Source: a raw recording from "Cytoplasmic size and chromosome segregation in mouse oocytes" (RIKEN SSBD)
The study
The authors artificially decrease or increase the cytoplasm of mouse oocytes, film them and controls through meiosis I, and test whether cytoplasmic size affects the acentrosomal spindle, the chromosomes and the control of anaphase entry.

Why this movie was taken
It is one of many raw recordings collected to compare oocytes with halved, doubled or control cytoplasm; the file name suggests it belongs to Figure 1C. Which group this oocyte is in was not recorded, nor was its stage at the first frame. Confocal. Left panel: fluorescence, a maximum projection of 11 planes 4 µm apart. The archive names no markers; green (EGFP channel) is probably spindle microtubules and magenta (mCherry channel) probably chromosomes, both inferred. Right panel: transmitted light, middle plane only. Field 53 µm, 0.119 µm per pixel. 200 frames, about 5.04 min apart, from 0 to 1003 min. Whole-field jumps are probably the microscope re-centring on the chromosomes. Images are smoothed, gamma 0.8, with one fixed contrast per channel, so a weak channel can show mostly background; bleaching is uncorrected. 22 frames are missing and black. It was not chosen for what it shows and may be uneventful.

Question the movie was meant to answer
How do the spindle and chromosomes behave over time in an oocyte of a given cytoplasmic size, and does that behaviour depend on the size?

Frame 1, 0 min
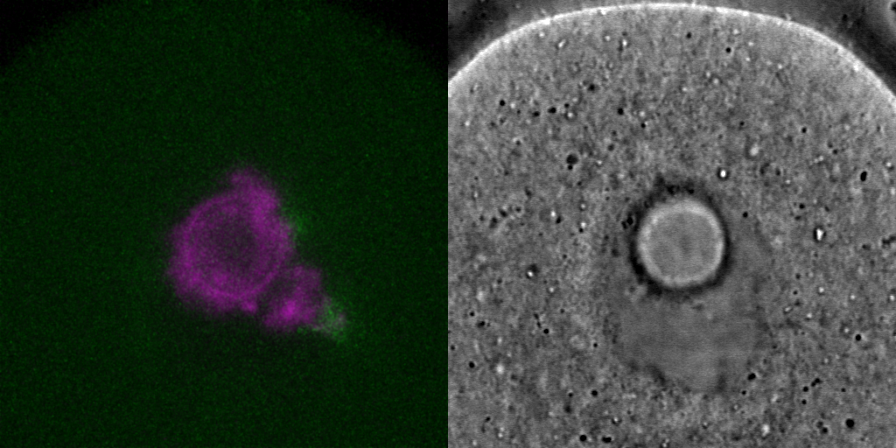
A mouse oocyte is waiting at the threshold of meiosis I. Its task is to turn twenty paired homologous chromosomes (bivalents) into two sets, keeping one and discarding the other in a small polar body. Mouse oocytes have no centrioles. From other work, many microtubule-organising centres, together with chromatin-driven nucleation, build a microtubule ball that becomes bipolar. The spindle aligns the bivalents, and the checkpoint delays anaphase until kinetochores are attached. The experiment asks whether cytoplasmic volume, which sets the supply of spindle components and dilutes signals from kinetochores, alters these steps. Only part of the cortex is in view, so I would not assign this cell to a size group.

The oocyte is most likely still at the germinal vesicle stage. Its nucleolus, about 10 µm across, is intact beside a granule-poor patch of nucleoplasm; the patch looks irregular and lacks a crisp envelope, but this plane is probably off the nuclear equator, so that alone does not show breakdown. The probable chromosome marker rings the nucleolus, with further clumps beside it, so chromatin is still perinucleolar and uncondensed. The probable microtubule signal is limited to faint patches against the chromatin, likely early organising centres. No spindle exists yet.

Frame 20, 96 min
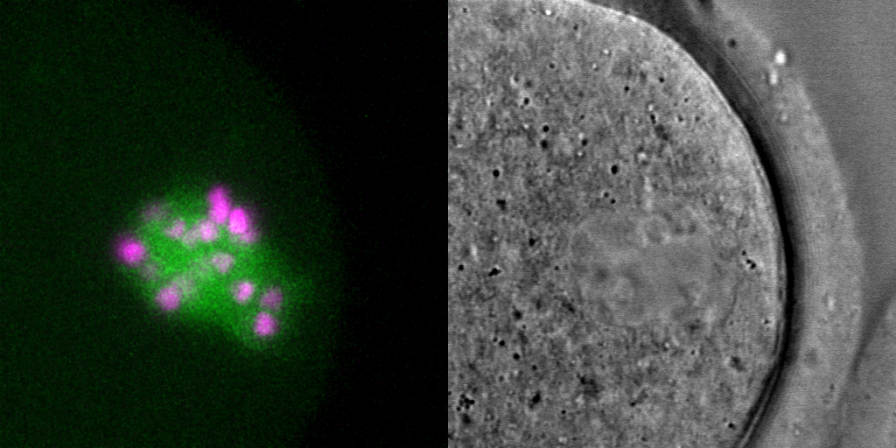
The oocyte has broken down its germinal vesicle and is building a microtubule mass among its bivalents. The nucleus still had a crisp envelope and intact nucleolus at 30 min; by 40 min both were gone, and the chromatin had collapsed into a compact, brighter clump. That is the sequence expected when CDK1 activity rises, lamins disassemble and chromosomes condense.

Microtubule signal was still faint at 50 min. It wrapped the clump by 66 min and then rose more than threefold in total by 96 min, to fill a granule-poor region a little over 20 µm long. Nucleation probably reflects tubulin and assembly factors meeting chromatin-generated Ran-GTP and the organising centres. As the mass grew, the chromosomes separated into distinct bodies, many at its edge, consistent with microtubule-driven outward transport seen in other mouse oocytes. The mass is slightly elongated, but has no clear poles or metaphase plate, so this is early prometaphase.

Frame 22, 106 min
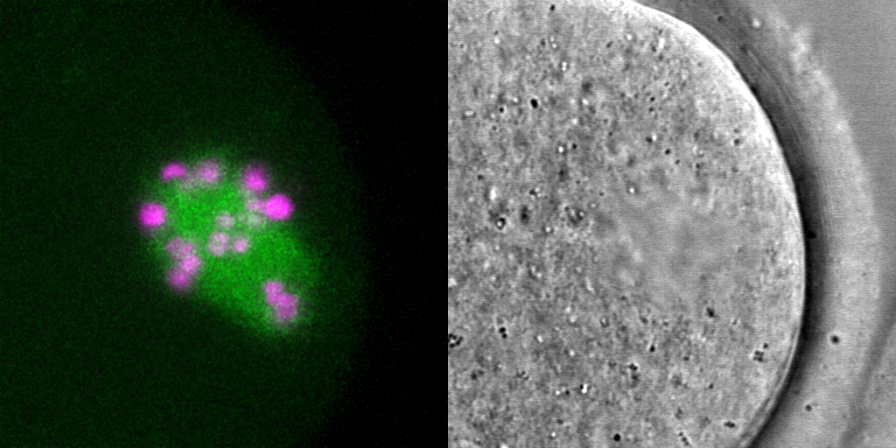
The oocyte continues its early prometaphase sorting: bivalents are carried to the surface of the microtubule mass while its interior fills with polymer. Over these 10 min the probable microtubule signal became somewhat more continuous, and more of its core is now free of chromosomes. Most bivalents lie along the rim, and three that were loosely spaced at the end nearer the cortex have drawn into one tight group. Bivalents that still appear central may be on the upper or lower surface, because the projection collapses depth.

In other mouse oocytes, chromosomes move outward over the microtubule ball, probably by chromokinesin and microtubule pushing along their arms, and then gather into a belt around its middle before stable kinetochore attachment. The peripheral arrangement fits the first of these steps, but the outlying group shows that no complete belt has formed. The mass remains elongated, roughly as it was, without focused poles, so bipolarity is not yet established.

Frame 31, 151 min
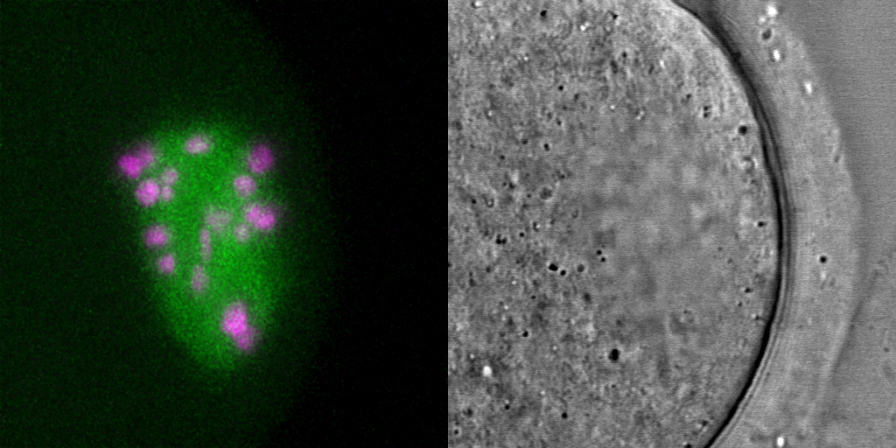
The oocyte is lengthening its microtubule mass, but its bivalents have not gathered into a belt. The probable microtubule signal now spans roughly 30 µm by 17 µm, up from about 25 µm long at 106 min. The signal per unit area fell by about 14% as the area grew by more than a third, so the total rose by only about a fifth, and most of that gain had come by 111 min. Much of the later elongation is therefore better explained by microtubules being redistributed or slid outward than by a large gain in polymer, although bleaching could hide some growth.

The bivalents have moved with this growth. Those crowded around one end at 106 min had spread into rows along both flanks by 131–141 min, and others overlie the middle. At least one of these is now drawn out along the mass's long axis, perhaps an early sign of opposing pulls, though its orientation in the projection could look the same. The outlying group keeps its place near the narrower end.

The long axis has turned more nearly parallel to the adjacent cortex, without clear migration. One end is broad and neither is sharply focused, so the oocyte remains in prometaphase, with elongation ahead of congression.

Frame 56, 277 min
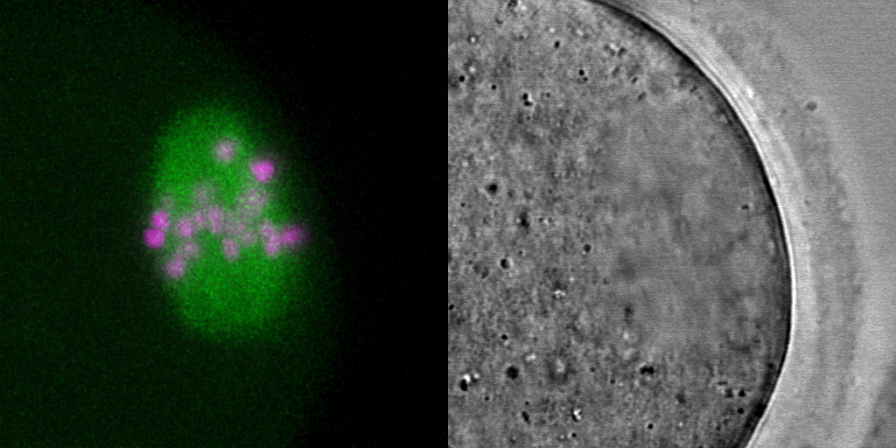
The oocyte has gathered most of its bivalents into a prometaphase belt around a spindle that now looks bipolar. Congression began at the narrower end: the outlying group there separated by 171 min and had moved inward by 192 min, leaving that end clear. The opposite end cleared more slowly. By 237–257 min, most bivalents crossed the middle between two chromosome-free halves, probably drawn there by chromokinesins and kinetochore–microtubule interactions as microtubules sorted into opposing arrays.

The probable microtubule mass is still about 28 µm long, so it has reorganised rather than grown, and its ends remain broad, as is common in acentrosomal spindles. Its long axis swung almost perpendicular to the nearby cortex at 237 min, then back to nearly parallel, with no clear migration.

Alignment is incomplete. Two bivalents now lie off the belt toward one pole, and different stragglers appeared earlier, suggesting attachments still being corrected. The bivalents have not visibly separated into two sets, so this is late prometaphase.

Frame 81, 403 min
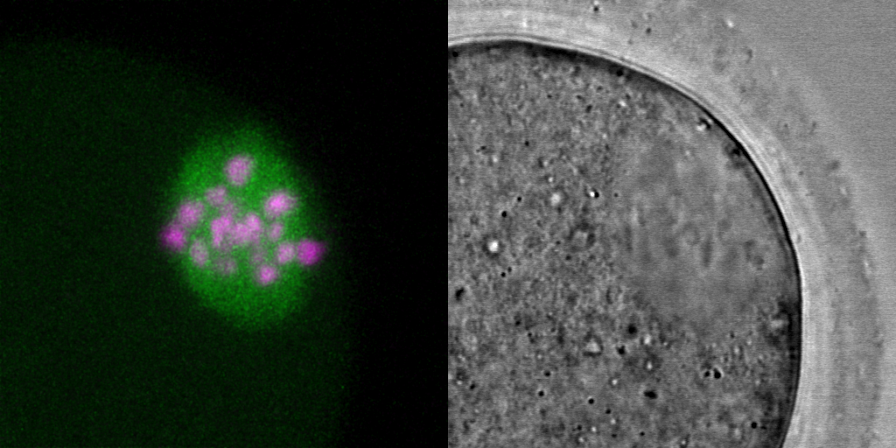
The oocyte brought its bivalents to a nearly complete metaphase I alignment, and the spindle then probably tilted relative to the imaging plane. The two stragglers had joined the belt by 297 min, consistent with continued attachment correction and chromokinesin-driven congression. The belt was still only about 8 µm thick near 370 min, crossing a spindle about 26 µm long.

By 403 min the bivalents are scattered over about 15 by 19 µm, but the probable microtubule mass also looks shorter, about 23 µm, at an unchanged width near 17 µm. A tilt of roughly 40° would produce both the shortening and the broader-looking belt, so an oblique view explains this better than a collapse of alignment. Real loss of alignment cannot be excluded, especially for the bivalent nearest one end.

The spindle has crept toward the cortex. Its centre lay about 15 µm from the nearest visible cell edge around 150 min, about 12–13 µm at 277 min and about 11 µm now, with one flank facing that edge. This is a slow approach over a short distance, and movement in depth is not visible. No two sets have moved apart: about six hours after breakdown, anaphase has not begun, and whether the checkpoint is still active cannot be seen.

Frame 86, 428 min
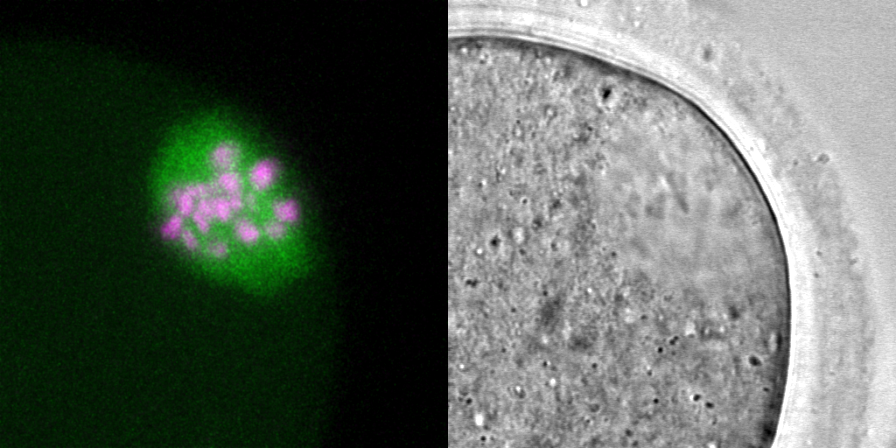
The oocyte is holding its bivalents in a prometaphase-to-metaphase I arrangement while the spindle rocks beneath the cortex; it has not entered anaphase. At 408–413 min many bivalents formed an open ring or horseshoe around a chromosome-poor centre, which fits a belt seen obliquely and favours tilt over a collapse of alignment.

By 418 min several bivalents appeared as short rods roughly parallel to the spindle's long axis, also seen in transmitted light. That shape suggests homologous kinetochores being pulled toward opposite poles while chiasmata hold the pairs together, although orientation alone could make them look longer. By 428 min the bivalents occupy a slightly narrower band, about 13 µm along the axis, and both ends of the probable microtubule mass are clearer, especially the one away from the straggler.

That bivalent, still nearer one pole, may be misaligned or on the tilted belt's edge. The spindle, about 23 µm long, has neither lengthened nor clearly migrated; its flank still faces the cortex.

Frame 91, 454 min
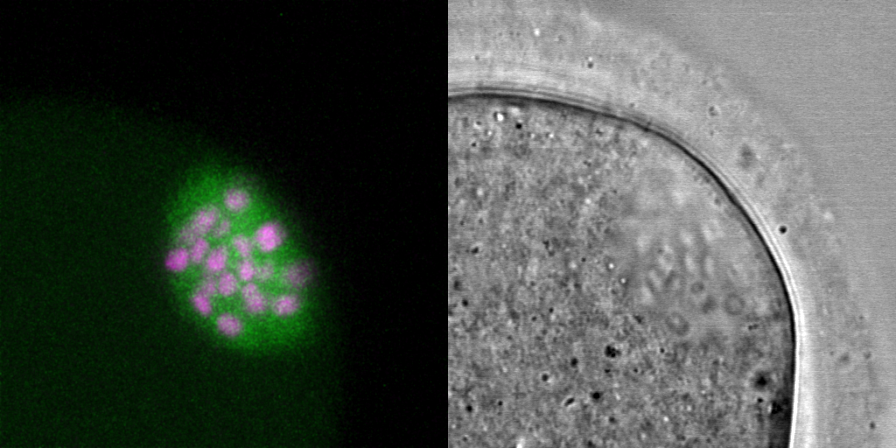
The oocyte still holds its homologues paired in metaphase I or late prometaphase, while the spindle turns beneath the cortex. By 438–444 min the bivalents had drawn into a diagonal band across the middle, with both ends of the probable microtubule mass largely chromosome-free. The band began to open by 449 min, and by 454 min the bivalents were spread over much of the spindle. The long axis swung by about 20° between 449 and 454 min, with the spindle's flank still near the cortex, while its length barely changed, at about 24 µm.

A band that forms and disperses within minutes, just as the spindle rotates, suggests a belt rolling in depth, probably through cytoplasmic or actin-driven forces. The steady length does not support a large further tilt, so some real loosening of alignment remains possible. The straggler described at 428 min may therefore have been at least partly a matter of viewing angle.

Spread out, the chromosomes resolve into roughly 20 bodies, the expected number of bivalents. That count, and the absence of two separating sets, suggests that chiasmata are still holding homologues together and anaphase has not begun.

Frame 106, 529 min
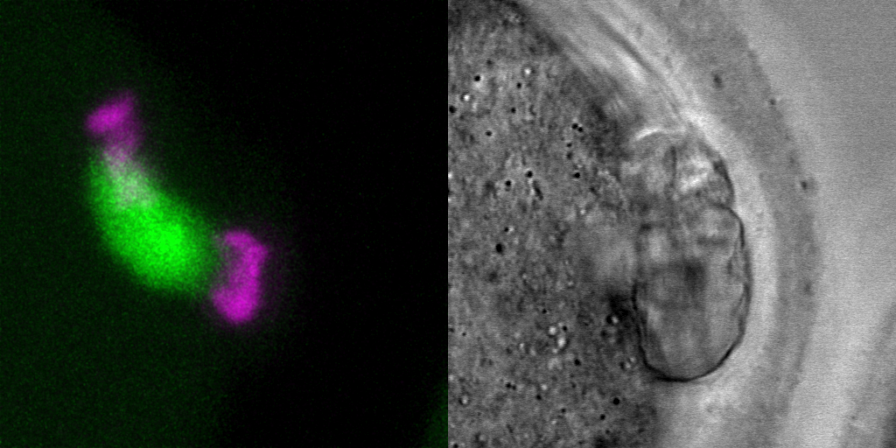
The oocyte has gone through anaphase I, and its cortex is bulging over one of the two chromosome sets. Homologues stayed spread through the spindle to 489 min, still as about 20 bodies. By 499 min there were at least 30 smaller ones, seen nearly end-on, so homologues had begun to part, about 7.7 hours after breakdown. By 504 min they formed two opposed plates. The checkpoint has therefore been satisfied or overridden, letting APC/C trigger separase to cleave arm cohesin.

The two sets moved from about 9 to 21 µm apart by 529 min and compacted, while probable microtubules concentrated between them. Such a central spindle, bundled by PRC1 and kinesins in other cells, probably helps push the sets apart and guide cytokinesis. The cortex was already bulging at 499 min and became a granule-poor, lobed protrusion; one set lies in it, about 5 µm from the visible cell edge. In other mouse oocytes, falling Cdk1 activity triggers actin polymerisation that drives the anaphase spindle into the cortex and makes it protrude (PMC6168559).

This spindle lay with its flank to the cortex and probably swung one end outward between 499 and 504 min. The other set is still spread along the near end of the midzone, but no chromosome is clearly left behind. Abscission is not evident.

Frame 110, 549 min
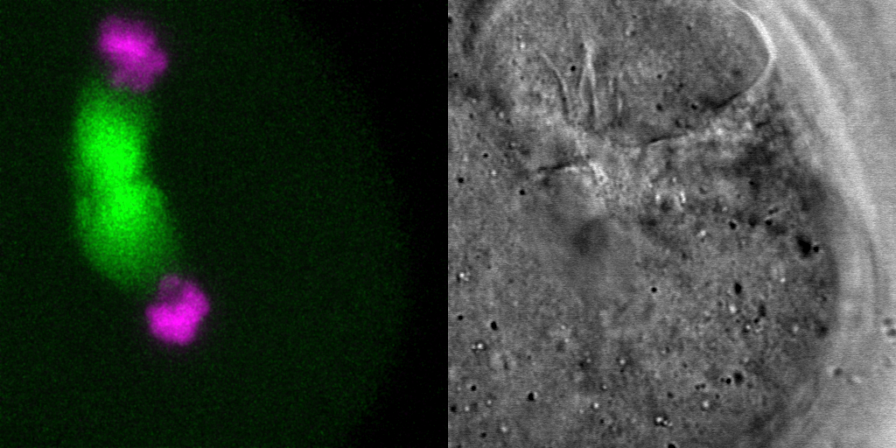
The oocyte has moved from anaphase into telophase, and cytokinesis is indenting the spindle midzone. The two homologue sets separated further, from about 21 to 32 µm, and each compacted. The one that overlapped the midzone at 529 min has cleared it, leaving no obvious laggard. Probable microtubules between them straightened into a column about 22 µm long, consistent with antiparallel sliding. By 544–549 min the column has a notch on its cortex-facing side, beside a new boundary in transmitted light, so an actomyosin furrow is probably cutting in from the nearer cortex. In other mouse oocytes, spindles lying flat near the cortex furrow on the near side only (PMC6168559). The compartments still share this midzone, and abscission is not evident.

The two sets have begun to trade places. The protrusion over the leading set swelled at every step and filled with granular cytoplasm. Its set moved inward, from about 5 to more than 20 µm from the visible cell edge, and by 549 min the cleft between the protrusion and the bulk cytoplasm was no longer seen. Across the furrow a second, smoother lobe with folds formed around the set that had stayed behind. Cytoplasm may be flowing into the protrusion, or the protrusion may be rejoining the oocyte. Division could be unusually equal, or the smoother lobe could become the polar body. Both extend out of view.

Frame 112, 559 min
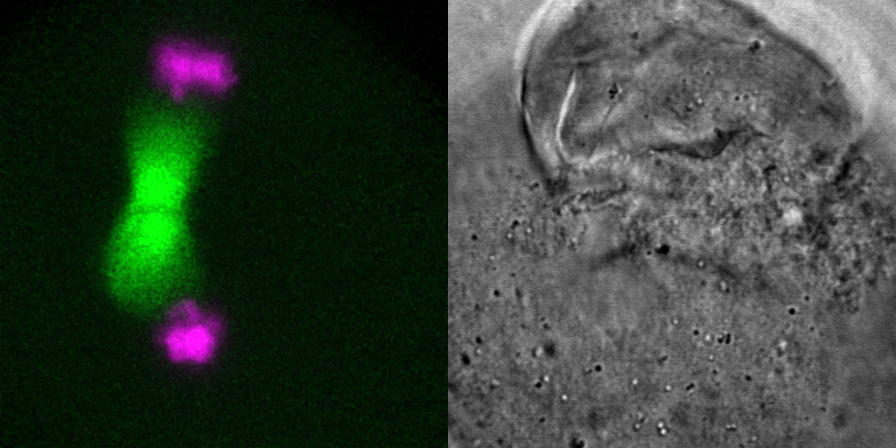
The oocyte is holding its furrow around the spindle midzone, while chromosome separation has stopped: the two sets remain about 32 µm apart. The probable microtubule column is still about 22 µm long, and its waist, at 5–6 µm, has not measurably narrowed since 549 min, but its ends now flare into an hourglass centred at the boundary between the compartments. By 559 min a thin, dim line, only hinted at before, crosses the brightest part of the waist. In other cells, such a gap marks dense antiparallel overlap packed with midzone proteins that can exclude a microtubule label, so a midbody is probably forming. The microtubules still cross the waist, so abscission is not evident.

The set now nearer the zona has widened into a bar across the axis, through spreading or rotation, whereas the other stays compact. The bar lies in the smooth, folded lobe, now notched at its base. It is the set that stayed behind in the oocyte when the first protrusion formed; the set that led into that protrusion now lies deep in the granular compartment. This favours the smooth lobe as the polar body, though at about 40 µm across it looks unusually large.

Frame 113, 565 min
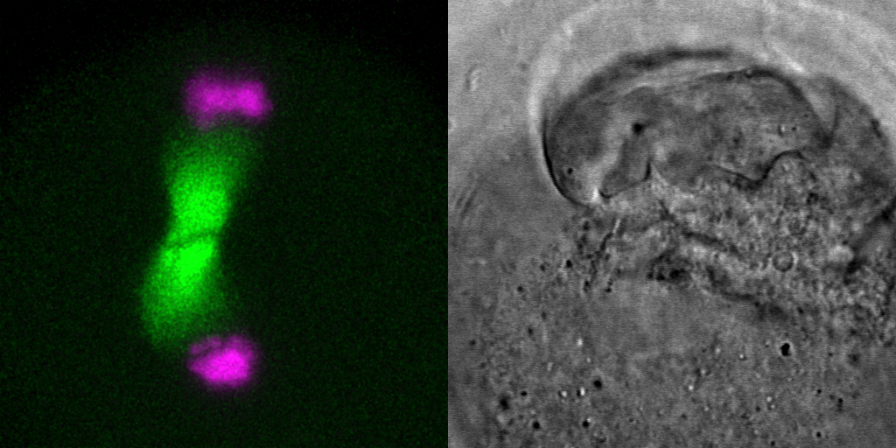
The oocyte is consolidating its midbody while the furrow tightens slowly. The thin dark line across the probable microtubule column is now sharper and lies obliquely, dividing it into two bright halves. This strengthens the reading of a packed antiparallel overlap that excludes the label. The waist has narrowed only slightly, to about 5 µm. The column also bends there, probably because the furrow or shifting cortex is pressing on it unevenly. Microtubule signal still flanks the line on both sides, so abscission is not evident. The chromosome sets remain about 31–32 µm apart, indicating that separation has essentially ended.

The smooth lobe has changed faster, looking lower and narrower, about 35 µm across, with a more continuous, scalloped inner edge. Cortical contraction may be reshaping it, though a small focus shift could contribute. The chromosome set nearer the zona still overlies it, but the midbody line lies about 7 µm inside its edge, among folds in granular cytoplasm. That edge may therefore not be the division plane, so the polar body's extent remains uncertain.

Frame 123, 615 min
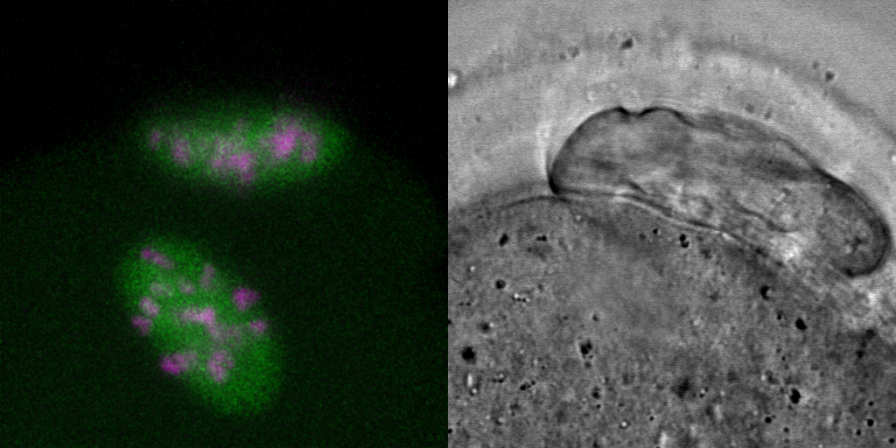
The oocyte has completed most of first polar body extrusion and is entering meiosis II directly, apparently without an intervening nucleus. The furrow narrowed the midzone from about 5 µm to under 2 µm by 585 min, while its label-poor central band widened. By 590 min the probable microtubules formed two cones pointing across an empty gap, so the midzone bridge had been dismantled or cut, although membrane abscission cannot be resolved.

The cones faded within about 15 min as fainter polymer gathered around each chromosome set. The sets then loosened into separate bodies, probably sister-chromatid pairs. Renewed CDK1 activity and Ran-driven nucleation probably build the oocyte's meiosis II array. It is about 24 µm long, with scattered chromosomes and no metaphase plate. The polar body also has signal around its set, which may be an array built from inherited cytoplasm or partly soluble label.

The smooth lobe flattened into the polar body, about 40 µm across, behind a smooth boundary, and the sets drew from 31 to about 22 µm apart as it did. The set that first led into the protrusion has stayed with the oocyte, and the one left behind at 504–529 min has been discarded. The side that protruded first was therefore not the side extruded, and near-equal division is now unlikely.

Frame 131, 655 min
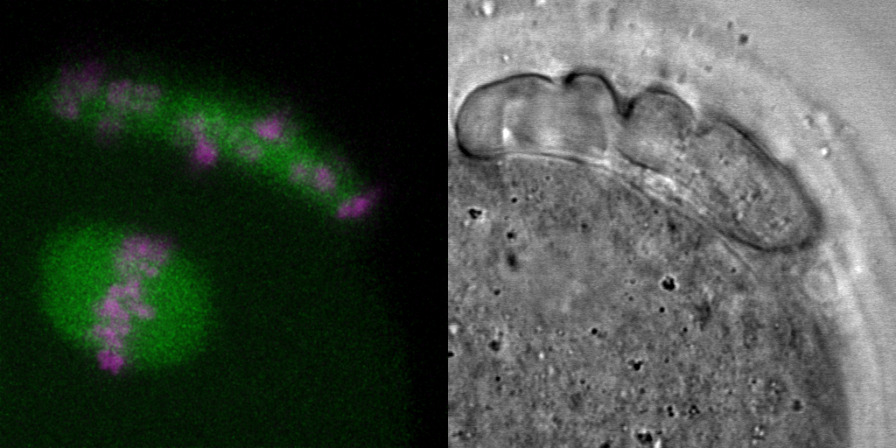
The oocyte has assembled a bipolar meiosis II spindle and aligned its chromosomes quickly. They were still scattered at 620 min, formed a broad band about 10 µm thick by 630 and crossed the middle as a 7 µm plate by 640. Each is probably a sister-chromatid pair, drawn in by chromokinesins and kinetochore-microtubule attachments. Meanwhile the probable microtubule array changed from about 24 by 13 µm to a rounder 22 by 16 µm, although tilt could contribute. Its axis turned from oblique to nearly parallel with the cortex, as is usual in mouse metaphase II. Sisters show no separation; in other mouse eggs, Emi2 restrains APC/C here, but arrest needs longer observation.

The polar body did not align its set. Chromosomes spread along a thin band that lengthened from about 20 to 40 µm, nearly spanning this flattened, increasingly lobed cell. Its microtubules are probably disorganised and shaped by confinement, and some signal may be soluble label.

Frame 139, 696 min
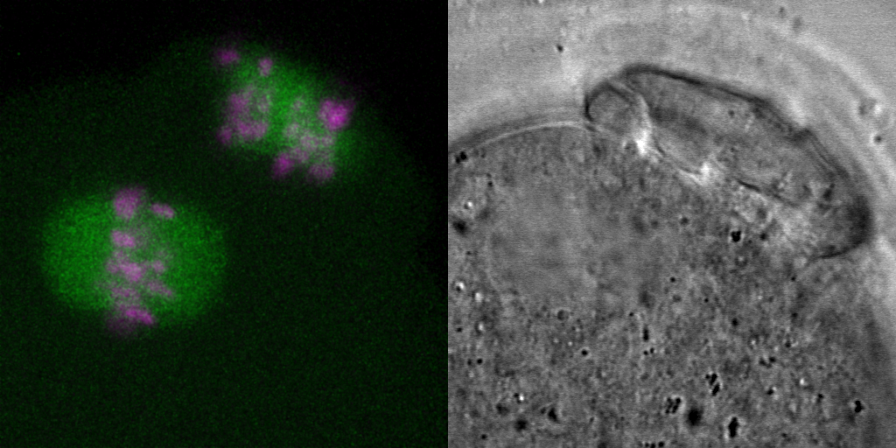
The oocyte is holding its chromosomes on a metaphase II spindle, while the polar body gathers its own dispersed set. The oocyte's plate has persisted since about 640 min with no sister separation, consistent with Emi2-dependent arrest but too brief to prove it. The spindle, about 22 by 15 µm, has turned slightly without obvious migration, and a few chromosomes now sit off the plate toward one pole. Because the plate was tight at 670–675 min, tilt or minor misalignment could explain this.

The polar body drew in its far end, shortening from about 46 to 38 µm, while its chromosome band halved from about 42 to 22 µm, mostly between 660 and 691 min. Cortical contraction or rotation in depth probably contributes, but confinement alone does not explain the larger chromosome change. Microtubule-based gathering is possible, since probable microtubules now form a compact mass with chromosomes around it, though no plate. Its inner boundary blurred, probably because it partly overlies the oocyte; fusion is not shown.

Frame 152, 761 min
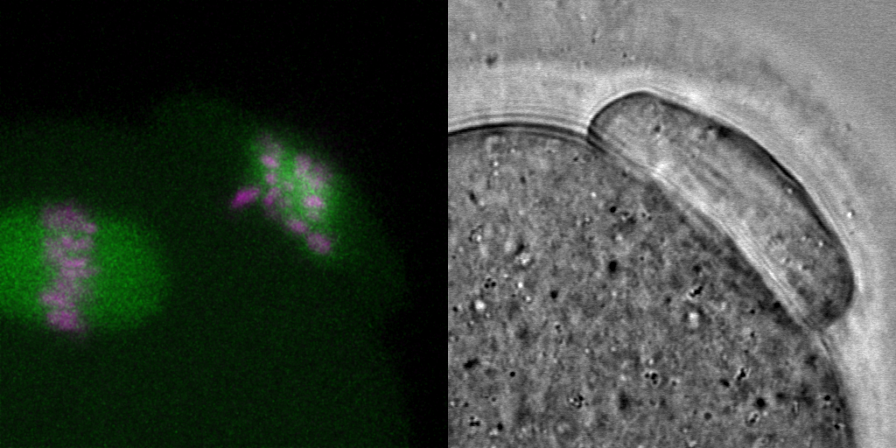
The oocyte keeps its sister chromatids together on a metaphase II plate, now held for about two hours. That strengthens the case for Emi2-dependent arrest, although APC/C activity is not measured here. The chromosomes lying off the plate at 696–716 min had largely returned by 741 min. After slight loosening at 751 min, the plate is again a band about 15 µm across the spindle, which favours view-dependent rocking or small oscillations over lasting misattachment. Any length change is unreadable because one pole has left the field.

The polar body continues gathering its chromosomes, perhaps through its remaining microtubules. Two outliers trailed at one end at 716–726 min and had joined the group by 741 min. The main cluster is now about 15 µm long, down from 21, with one chromosome projecting, but no stable plate. The cell's folds smoothed into a lens still about 38 µm long, perhaps through easing cortical contraction. Its continuous inner boundary supports separation from the oocyte, though altered focus may sharpen it.

